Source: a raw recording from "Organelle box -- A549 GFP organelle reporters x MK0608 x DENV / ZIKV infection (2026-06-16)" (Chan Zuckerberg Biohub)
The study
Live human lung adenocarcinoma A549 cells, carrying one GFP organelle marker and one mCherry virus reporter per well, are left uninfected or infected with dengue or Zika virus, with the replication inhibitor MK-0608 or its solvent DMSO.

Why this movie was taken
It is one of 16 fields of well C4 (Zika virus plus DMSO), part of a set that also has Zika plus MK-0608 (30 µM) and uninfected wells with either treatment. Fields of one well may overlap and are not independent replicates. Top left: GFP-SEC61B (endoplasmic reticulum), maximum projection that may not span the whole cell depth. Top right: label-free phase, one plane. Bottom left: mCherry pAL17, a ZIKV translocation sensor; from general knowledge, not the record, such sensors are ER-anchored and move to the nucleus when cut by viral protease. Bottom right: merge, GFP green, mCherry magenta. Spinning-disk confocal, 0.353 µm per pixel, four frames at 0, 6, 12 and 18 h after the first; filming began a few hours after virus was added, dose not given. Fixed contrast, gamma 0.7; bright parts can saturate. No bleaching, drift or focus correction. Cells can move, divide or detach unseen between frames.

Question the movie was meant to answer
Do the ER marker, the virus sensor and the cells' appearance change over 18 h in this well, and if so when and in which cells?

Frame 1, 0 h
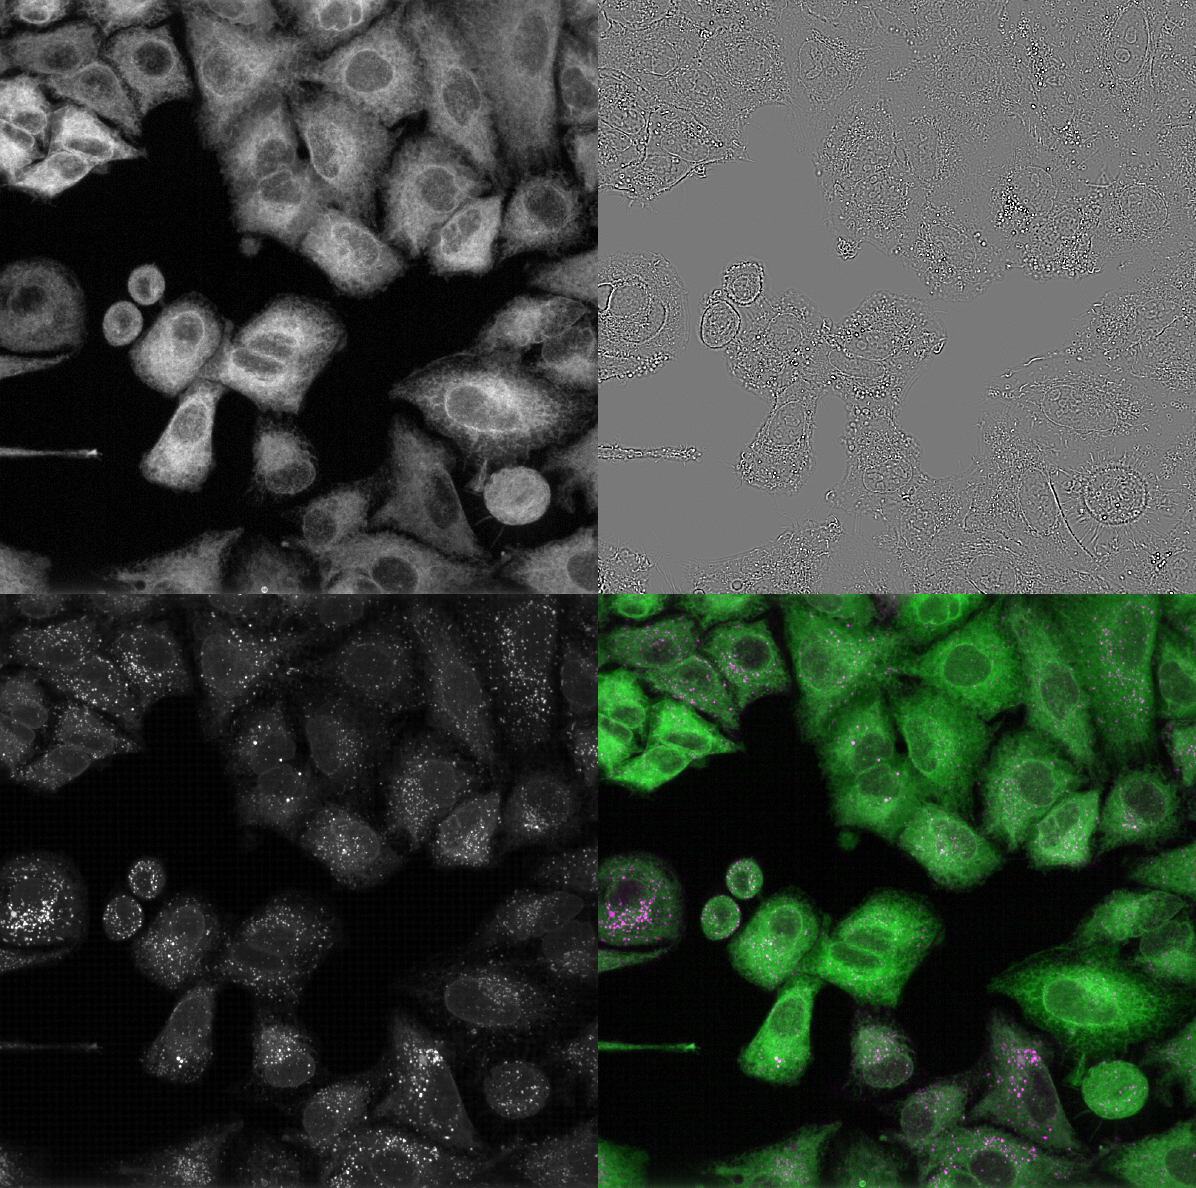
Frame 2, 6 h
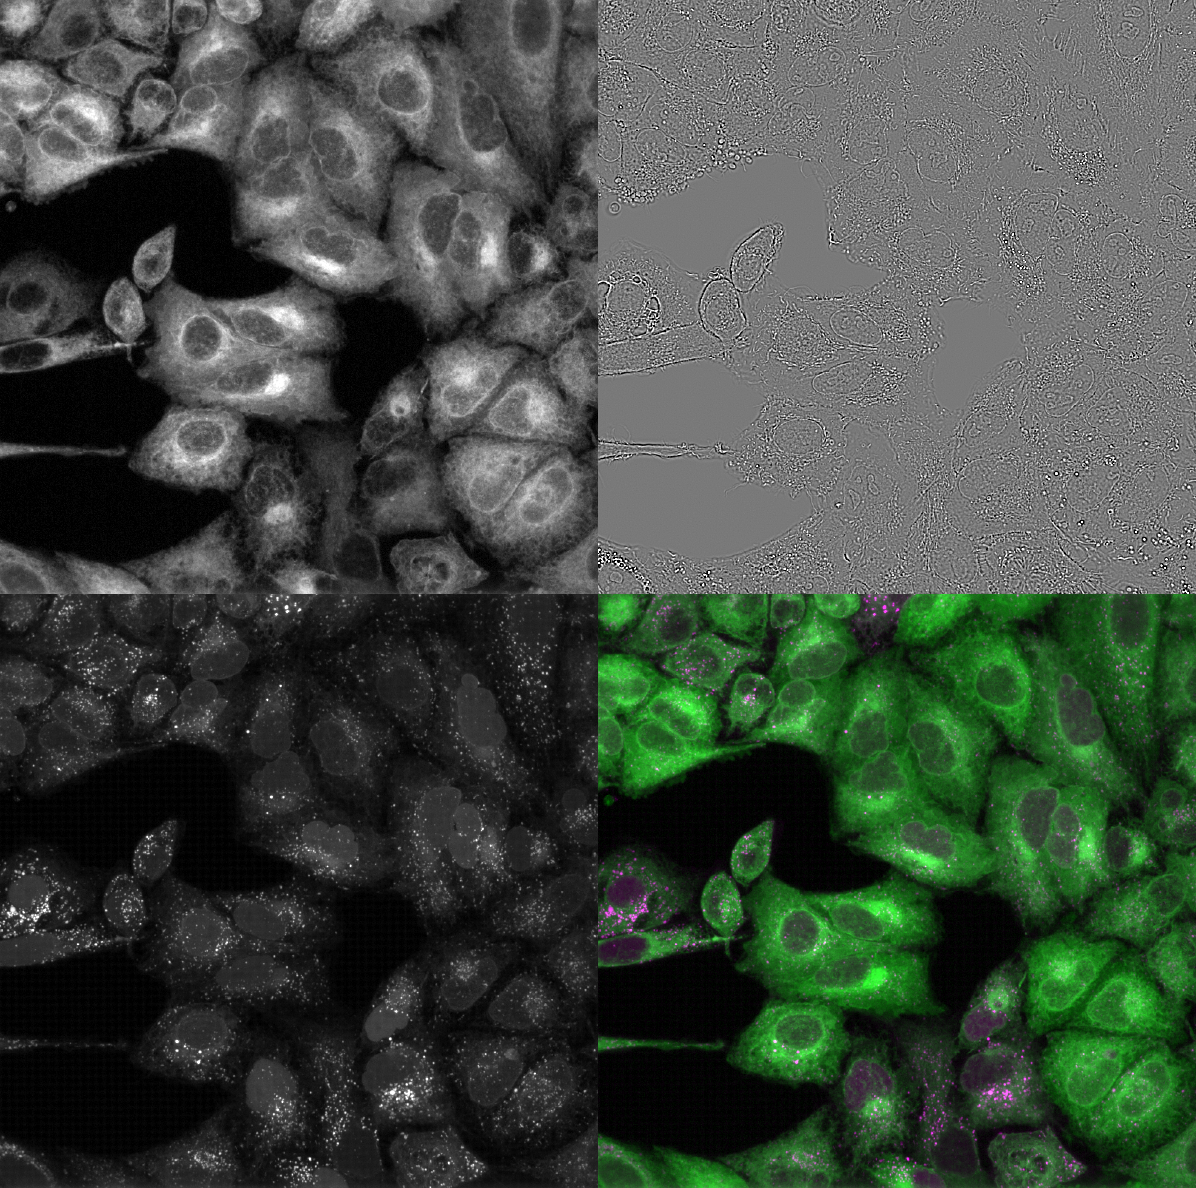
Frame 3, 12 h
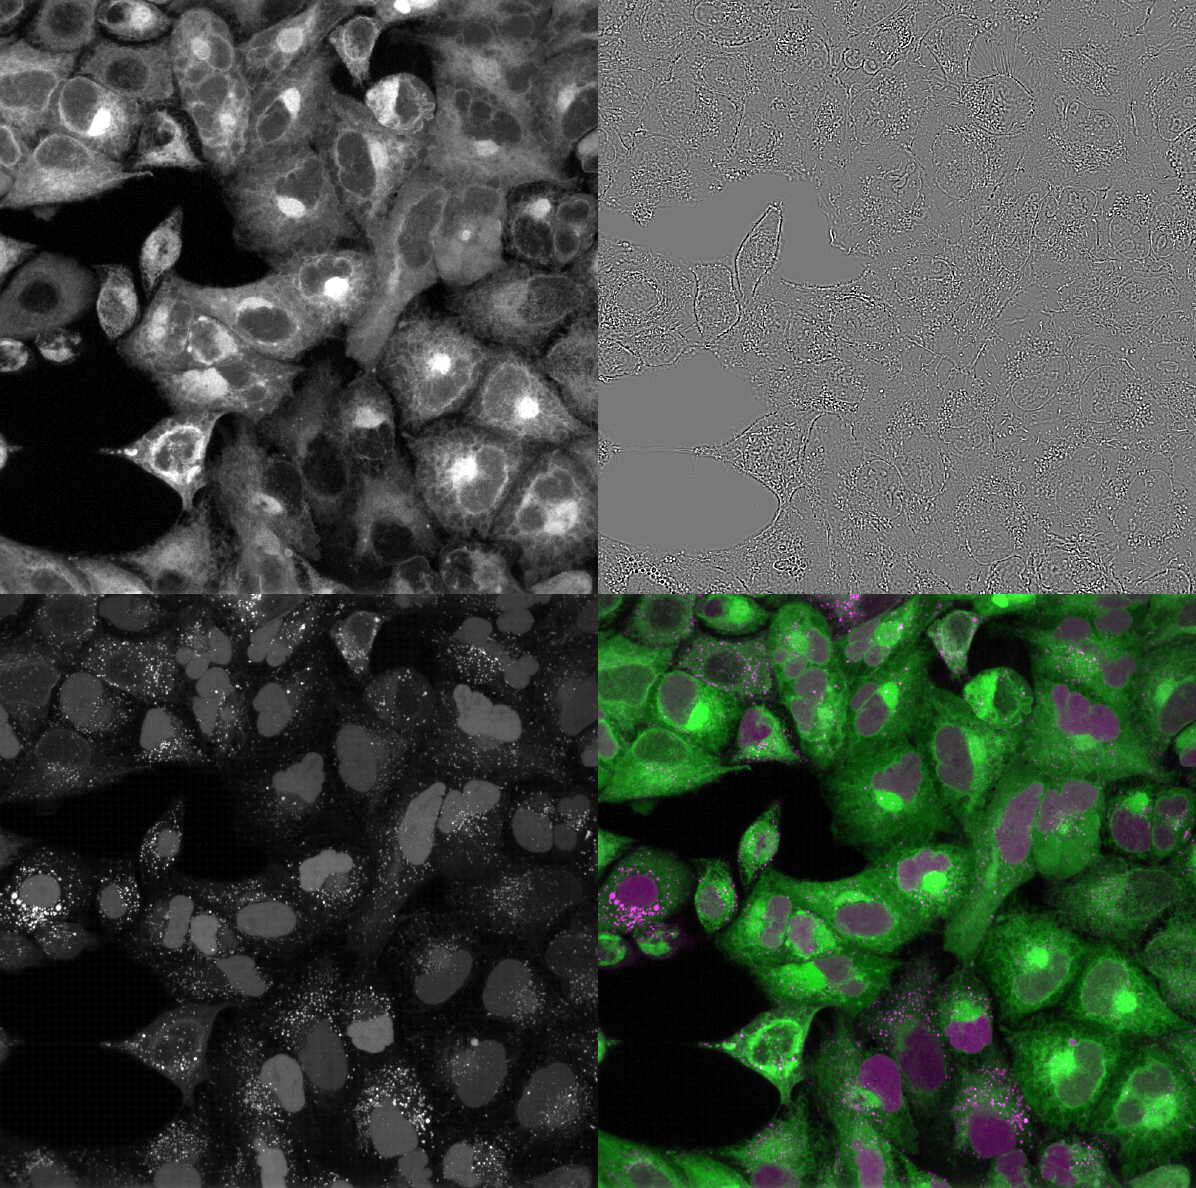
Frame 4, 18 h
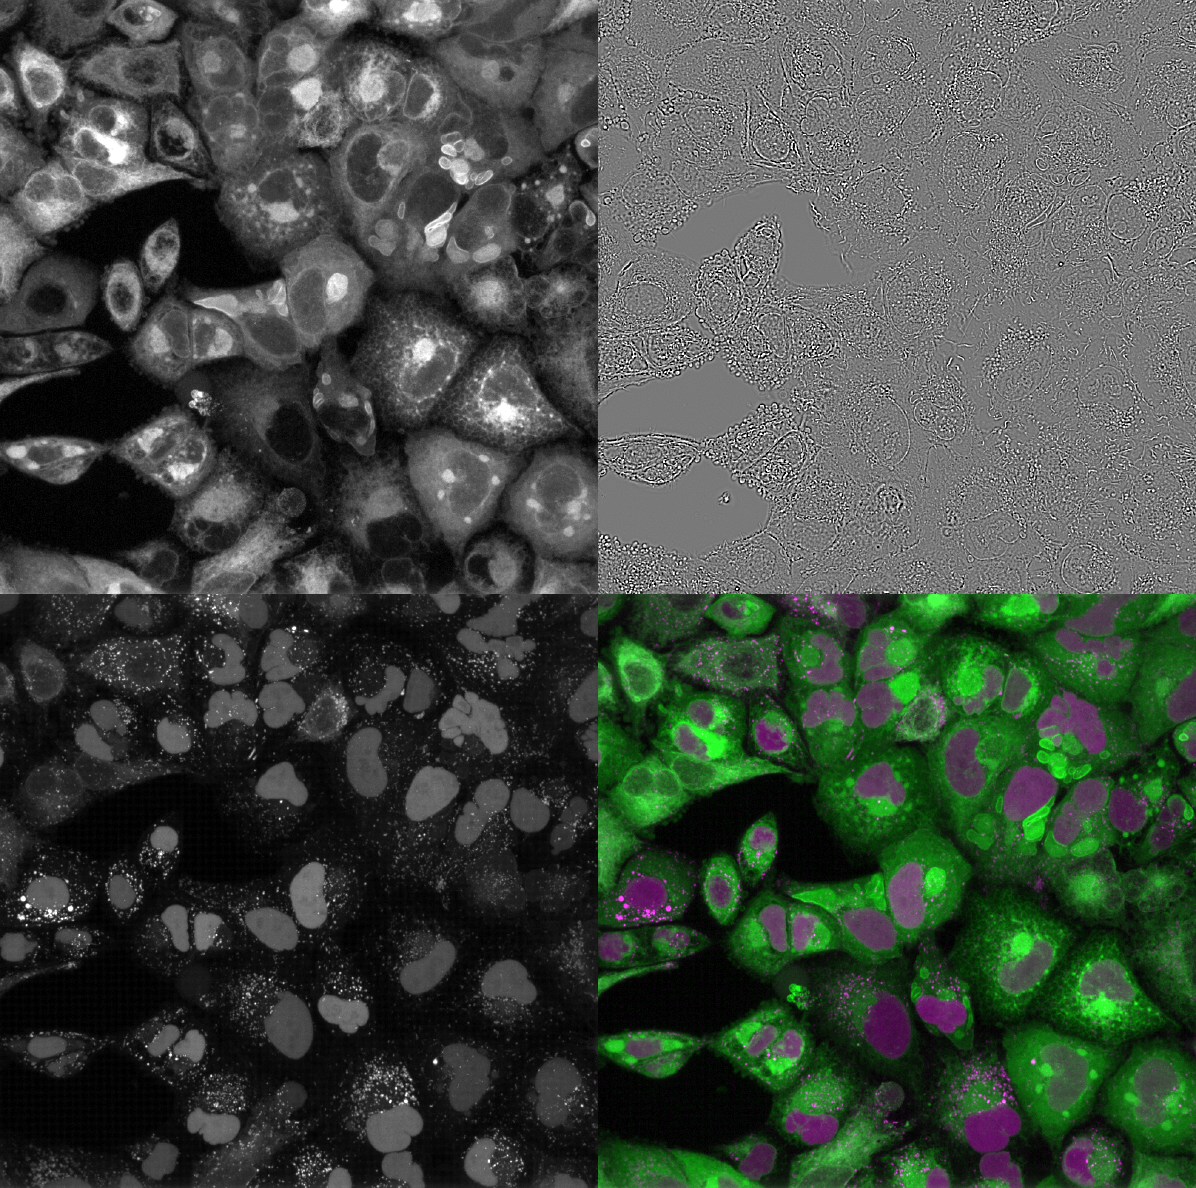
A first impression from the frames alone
ER masses are rich in SEC61B but show no matching rise in the ER-anchored sensor. The brightest SEC61B masses have no obvious counterpart in the mCherry panel and look almost pure GFP in the merge. If a mass were only thicker or crowded ER, uncleaved sensor should concentrate there too. Inference: the sensor is cut most completely at the mass, is excluded from it, or SEC61B is selectively recruited. That could mark a local protease-rich domain. The weak sensor and fixed contrast make this tentative.

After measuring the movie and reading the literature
Infected-cell ER masses do hold the virus sensor
The bright clumps of endoplasmic reticulum in Zika-infected cells look free of the red virus sensor mainly because red is displayed much more dimly than green; measured, red was raised in 48 of 49 clumps at 12 h and 53 of 56 at 18 h, though often somewhat less than green.

The tests that would settle the mechanism (NS3 stain, non-cleavable sensor, raw stacks) cannot be run here. What can be tested is whether the sensor signal fails to rise, and it does not fail.

In Zika-infected A549 cells SEC61B gathers into bright masses beside the nucleus by 12 h. The first reader saw no counterpart in the ER-anchored sensor and suggested local cutting or exclusion. With contrast stretched, the masses appear in mCherry as diffuse grey patches. Away from any detected punctum, mCherry was raised in 48 of 49 masses at 12 h (median 3.42x, GFP 3.58x) and 53 of 56 at 18 h (3.08x, GFP 3.76x). In the cluster of four at 12 h, three cells show 2.8-4.2x; the fourth is weaker, 1.6x and 2.3x.

Green light leaking into red does not explain it. Some cells in the same well carry no sensor, and their masses, nearly as bright in GFP, have almost no mCherry. They also show that the method reports no rise when there is none.

The illusion comes from the display: a typical mass at 12 h is RGB 53,187,53 in the merge, hence green, although its mCherry grey level is twice that of cytoplasm.

Some measurements go against strict proportionality. Among large compact masses, mCherry reaches 80% of the GFP ratio in only 9 of 16 and 8 of 16; 6 of 49 and 10 of 56 masses fall below 0.4 relative enrichment. Eight late smooth bodies rise only 1.1-1.6x. But dense ER in uninfected cells, at equal GFP enrichment, has a similar ratio (0.79, against 0.69-1.00 in infected fields), and no infected field is significantly lower. Values under 0.4 are somewhat commoner in infected fields (37/329 v 6/110). Three other fields of the well agree with the main movie; they are not independent.

Seen: red rises with green in nearly all masses measured in sensor-bearing cells. Untested: that it is uncleaved sensor, and that the masses are replication compartments. Maximum projection of thick regions, or haze from crowded puncta, could contribute to the joint rise.

The record has no paper. Perinuclear ER masses in Zika infection are established: PMC10754076, the nearest work, describes them live and places NS3 in them; PMC7708840 sees dense central ER with two ER markers; PMC9640912 pairs a similar sensor with an ER marker in dengue. Nothing new is left, apart from a faint, unexplained minority of late bodies. The finding should be closed, in the main, as a display effect.

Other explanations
Complete cleavage at the mass (local protease-rich domain): predicts flat or lower mCherry; contradicted in 48/49 and 53/56 masses. A partial local deficit (20-30%) is not excluded, but uninfected dense ER shows it too; about 5%.
Exclusion of the sensor or selective SEC61B recruitment: same contradiction as a general rule; still possible for the weak-rise minority (6/49, 10/56 below 0.4); about 7%.
GFP bleed-through: masses of GFP 68-79 in sensor-free cells carry mCherry 0.06-0.27; below 1%.
Haze or projection of crowded puncta: rise persists >1.9 um from detected punctum, but undetected or out-of-focus puncta cannot be ruled out on these images; about 15% as main cause.
Nuclear glow: pixels within 4 px of detected nuclei excluded in the automatic measures (3 px for hand-placed bodies); about 4%.

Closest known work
Nearest: PMC10754076 (opened, selected passages): ZIKV concentrates host ER in perinuclear main replication compartments in HeLa (50.9% of cellular ER v 26.7% in controls) containing NS1, NS2B, NS3, NS4B and dsRNA. Same: bright perinuclear ER masses. Differs: RR-mNeonGreen marker, no cleavable sensor compared.
PMC7708840 (opened, selected passages): dense central ER in ZIKV-infected U87 cells seen with luminal ERmoxGFP and membrane Sec61b-GFP. Same: dense ER shown by more than one reporter. Differs: fixed cells, no sensor.
PMC9640912 (opened, selected passages): FlavER, ER-anchored protease-cleaved GFP-NLS with mCherry-KDEL, live in dengue. Same: ER marker and translocating reporter together. Differs: dengue, other construct; no reporter/ER ratio in masses in passages read.
PMC8041242, PMC12699421, PMC13577408: search results only, not opened.
Left as new: nothing established; the reported sensor deficit is not there.

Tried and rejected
First puncta mask too wide (flagged up to about 90% of mass area); replaced by low percentiles and distance from detected spots. Low-percentile values did not exclude puncta fully and gave higher relative enrichment (1.02-1.13) than the spot-distance measure (0.84-0.76). Automatic masks include ordinary perinuclear ER, especially at 0-6 h and in controls. Fall in relative enrichment with time (main 0.91, 0.86, 0.84, 0.76): intervals overlap, other fields inconsistent, D4_12 also falls; not claimed. The first bleed-through regressions reached only GFP 24-49, one on 43 pixels; superseded by the sensor-free masses. A floor on tiny denominators makes some sensor-free masses in C4_3 score 1.6x falsely; corrected counts given. One C4_13 mass at 17x (ring mCherry 0.27) is an outlier and not used as evidence. P values treat masses as independent, which they are not.
Projection: GFP is a maximum projection and the mCherry projection is not stated. Projecting thick regions can raise both channels together, so a joint rise does not separate crowding from thickness, and puncta from several depths can add haze.

